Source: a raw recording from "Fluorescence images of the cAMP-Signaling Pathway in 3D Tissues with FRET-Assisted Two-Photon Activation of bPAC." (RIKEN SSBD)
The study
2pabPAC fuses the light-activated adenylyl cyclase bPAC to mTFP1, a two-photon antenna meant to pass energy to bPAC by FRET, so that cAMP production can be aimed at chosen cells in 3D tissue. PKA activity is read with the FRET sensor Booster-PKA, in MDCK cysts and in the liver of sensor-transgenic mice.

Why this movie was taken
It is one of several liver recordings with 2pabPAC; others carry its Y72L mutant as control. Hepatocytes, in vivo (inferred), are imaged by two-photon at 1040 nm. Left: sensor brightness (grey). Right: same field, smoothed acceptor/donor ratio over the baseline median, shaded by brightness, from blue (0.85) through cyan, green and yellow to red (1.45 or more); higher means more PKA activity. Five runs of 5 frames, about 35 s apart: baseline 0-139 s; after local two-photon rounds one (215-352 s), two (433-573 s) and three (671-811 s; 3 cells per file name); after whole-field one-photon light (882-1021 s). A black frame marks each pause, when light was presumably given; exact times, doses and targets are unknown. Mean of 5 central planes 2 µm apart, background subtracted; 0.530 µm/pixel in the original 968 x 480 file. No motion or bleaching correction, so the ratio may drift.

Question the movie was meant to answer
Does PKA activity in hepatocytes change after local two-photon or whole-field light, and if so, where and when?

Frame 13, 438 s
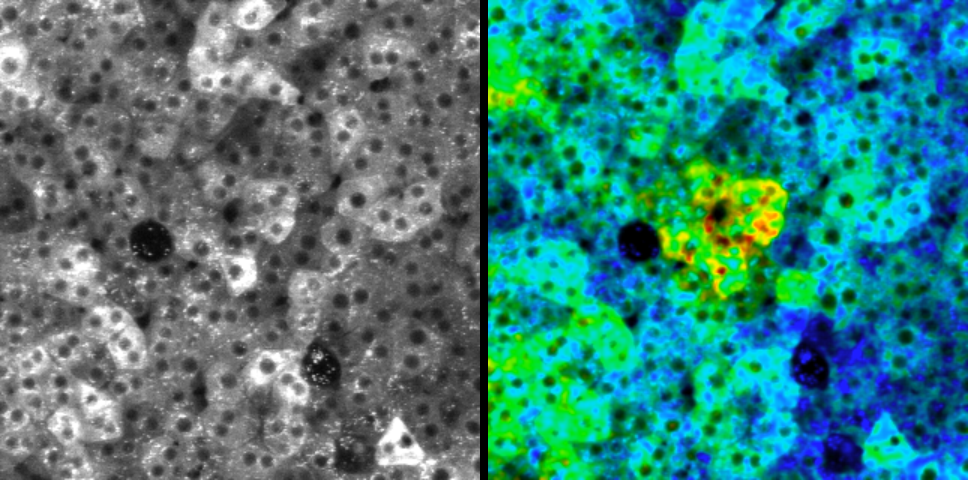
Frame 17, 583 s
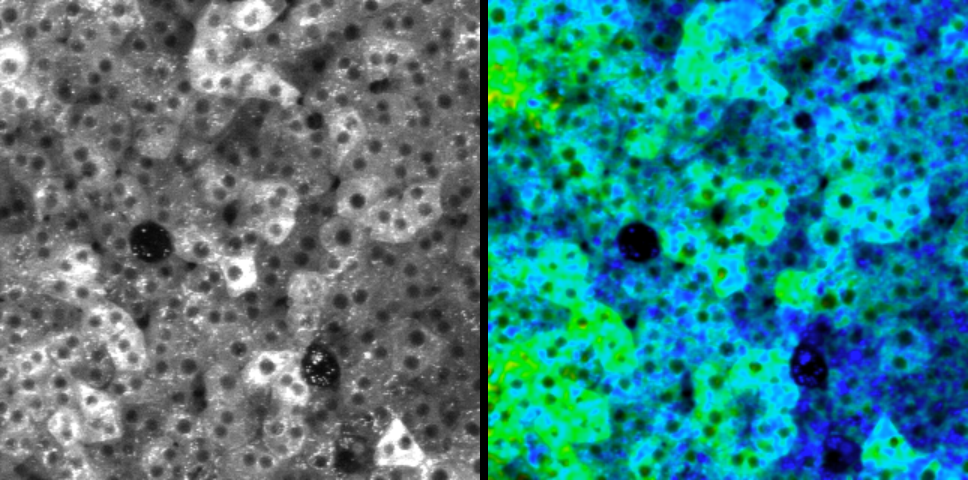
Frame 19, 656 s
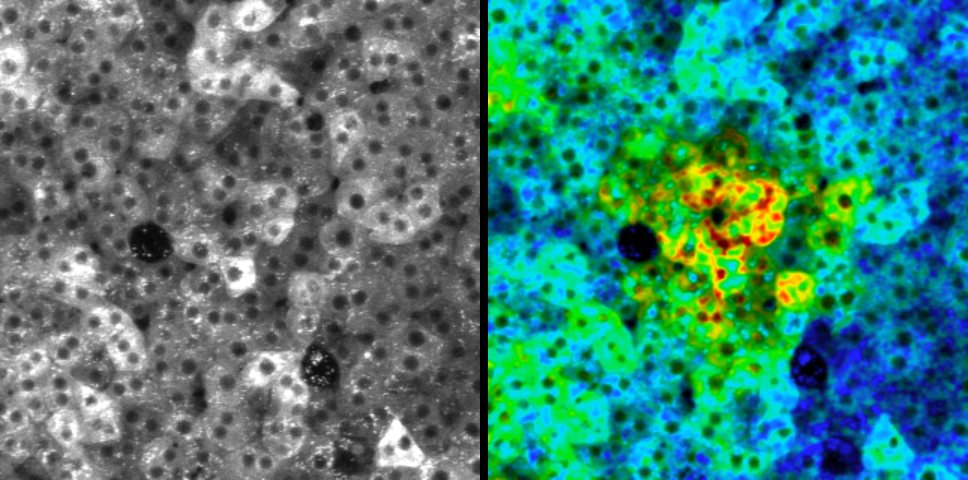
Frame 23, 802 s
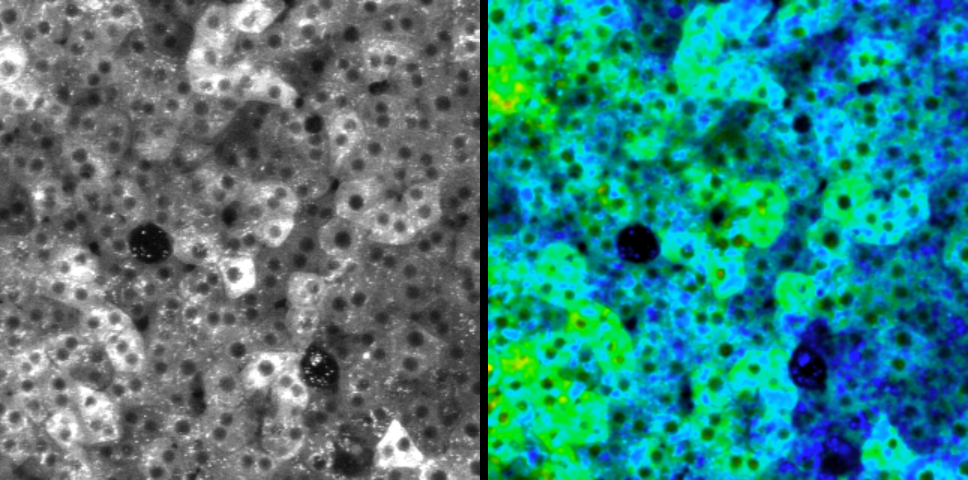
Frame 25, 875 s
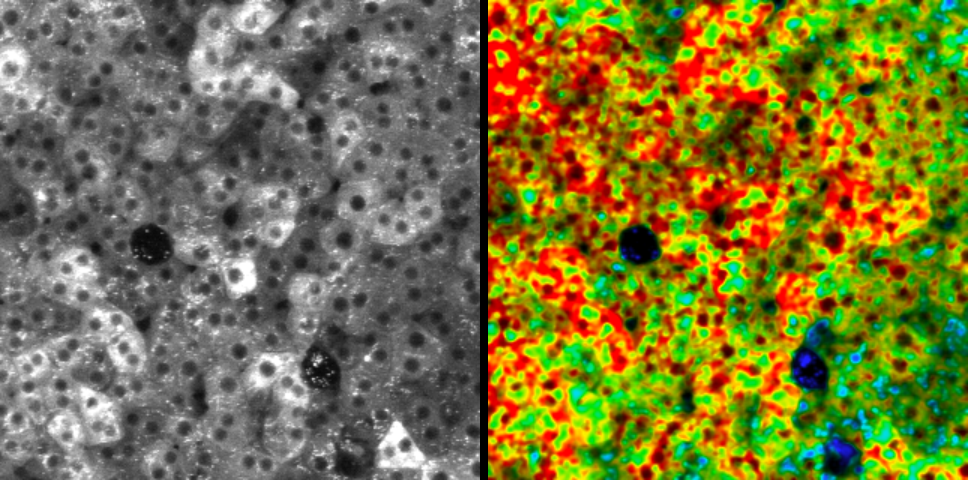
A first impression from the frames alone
The third local round recruits a wide ring after two confined rounds. Seen: the first two responses share one small footprint (219 and 438 s), then at 656 s cells on every side join, already near their highest in the first frame after the pause. Inference: a larger dose or more targets (the file name mentions three cells), stray light, gap-junction passage of cAMP, or a secreted relay could each do this. If the dose was equal, the jump would mean a threshold was crossed, for example saturated phosphodiesterase or opened coupling, which would be biologically important.

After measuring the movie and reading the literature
Third light pulse activates a wider liver patch
In one mouse-liver recording, two local light rounds switched on PKA around the same 30 or so nuclei and a third did so around 85; the cause was not tested, but more or wider light in the third round is the likeliest reason.

Limits first: what caused the change cannot be tested here. Light doses and targets are unknown, the pauses were not recorded, there is no blocker, and no other movie repeats local rounds.

What is seen is clear. Of 382 detected nuclear sites, 30, 33 and 85 showed a PKA rise above 0.08 in rounds 1, 2 and 3, with none in four baseline frames. Every site active earlier was active again, and 52 joined only in round 3. In the band 45-60 µm from the centre the counts were 0, 1 and 27 of 31; 12 of the 52 newcomers had shown weak earlier responses. The area above 0.1 was 3,835, 4,802 and 12,358 µm2. Choosing the ring from independent frames, or by fixed distance, gave the same result. Drift was at most about 1.3 µm, and no pixels were clipped at the red end. Each frame is a mean of five planes over about 8 µm with a smoothed ratio. That can blur borders and merge layers, so single-cell edges and cell counts are uncertain. It was applied alike to every round, so it cannot create a step between them.

The ring was highest in the first frame after the pause and then faded with the core. No strong front moved outward, although a very faint outer fringe lingered.

Why the third patch is wider is inference. The core rose only 1.3-fold while the ring rose about fourteenfold, so one cAMP pattern merely turned up does not fit a simple saturating sensor. New target positions, longer light or spread between cells remain. The file name mentions three cells for that round and the preceding gap was 17-22 s longer. In another 2pabPAC movie a single local round covered 9,253 µm2. Against simple target counting, a three-cell round elsewhere covered only 3,978 µm2, and three discs fitted the patch no better than one. One Y72L control showed a faint patch, the other none. Ring decay was faster than the core in round 3, but core decay varies between rounds by a similar amount, so nothing is built on it.

Gap-junction passage of cAMP is established in principle. The nearest opened study describes a prostaglandin-driven radial PKA spread in MDCK cells and epidermis. What is left as new is one size step in one liver recording. The source paper was not found, though the file name points to its Figure 4B and 4C. I put a history-dependent threshold at about 6%; the laser log would decide.

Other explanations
1. Equal dose with a nonlinear step (saturated phosphodiesterase, opened coupling, priming): about 7%. For: 52 new sites against a core rise of only 1.3x; amplifying one fixed cAMP pattern fails under a one-site sensor (20-29x needed in ring, 1.7-3.3x in core). A Hill exponent alone would not reconcile these (inference), but a core already near a lower ceiling could. Against: round 2 gave almost no ring gain over round 1; new targets explain the pattern equally. Ring decay (61 s) is not slowed, as saturated breakdown would predict.
2. Larger dose at the same targets with junctional spread: included in the best explanation, and not separable from added targets. For: dilation fits as well as discs; a faint fringe 36-48 µm beyond the earlier edge falls less at first (frame 20/19 ratio 0.8-1.0 versus about 0.55), as late spread would give, though it is only 0.007-0.021 high. Against: plateau 0.184 to 0.146 over 16 µm rather than steady fall; sensor saturation could flatten it.
3. Secreted relay (prostaglandin): about 7%. Against: no front advances after frame 19. But it could have passed in the unrecorded pause.
4. Scattered or out-of-focus light as main cause: about 9%. Each patch exceeds three cells, which scatter or spread could explain. Y72L controls do not exclude scattered excitation of the antenna.
5. Artefact of drift, display, clipping or averaging: about 2%.

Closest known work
Nearest opened: PMC10945702 (passages). Calcium-triggered prostaglandin E2 makes PKA activation spread radially over about 100 neighbours within 100 µm in MDCK cells, and over a smaller radius in mouse epidermis. Same: FRET readout of PKA (Booster-PKA in MDCK), round patch fading in minutes. Different: secreted signal, followed in time; here liver, direct cAMP production, no visible front. Left as new: only a step in patch size between rounds in one liver recording, with doses unknown.
PMC3887319 (opened): liver review; cAMP passes through gap junctions. No light-dose footprint.
PMC3849486 (opened): cAMP redistribution through Cx26 activates PKA in HeLa; Cx32 and Cx43 did not do so there.
PMC7866863 (opened; abstract): donor-to-reporter cAMP assay through Cx43 in HeLa.
PMC11496778 (opened, no keyword match; abstract): prostaglandin from single cells read with Booster-PKA.
PMC13360413 (opened, no match). PMC8522238 and PMC5544736: abstracts only, PAC tools.

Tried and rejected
Finding targets from lasting dimming: none seen; the same maps show faint transient dimming of the active area, but small bleaching could be missed.
Three-target disc model: not better than one large disc. Four discs fit slightly better (0.84) with more parameters; not meaningful.
Sensor expression: r = -0.07. Ring cells being generally more responsive: no, whole-field rise 0.319 versus 0.310 outside.
Faster decay in the ring as evidence of a lower cAMP dose: dropped. Ring 61 s differs from round-3 core 77 s (bootstrap 54-68, 72-82), but the core itself was 65 s in round 2 and 75 s in round 1.
Outward wave after frame 19: main edge does not advance; faint fringe only.
Selection of the ring on the frame being measured: tested with independent frames and a fixed annulus; result stands.

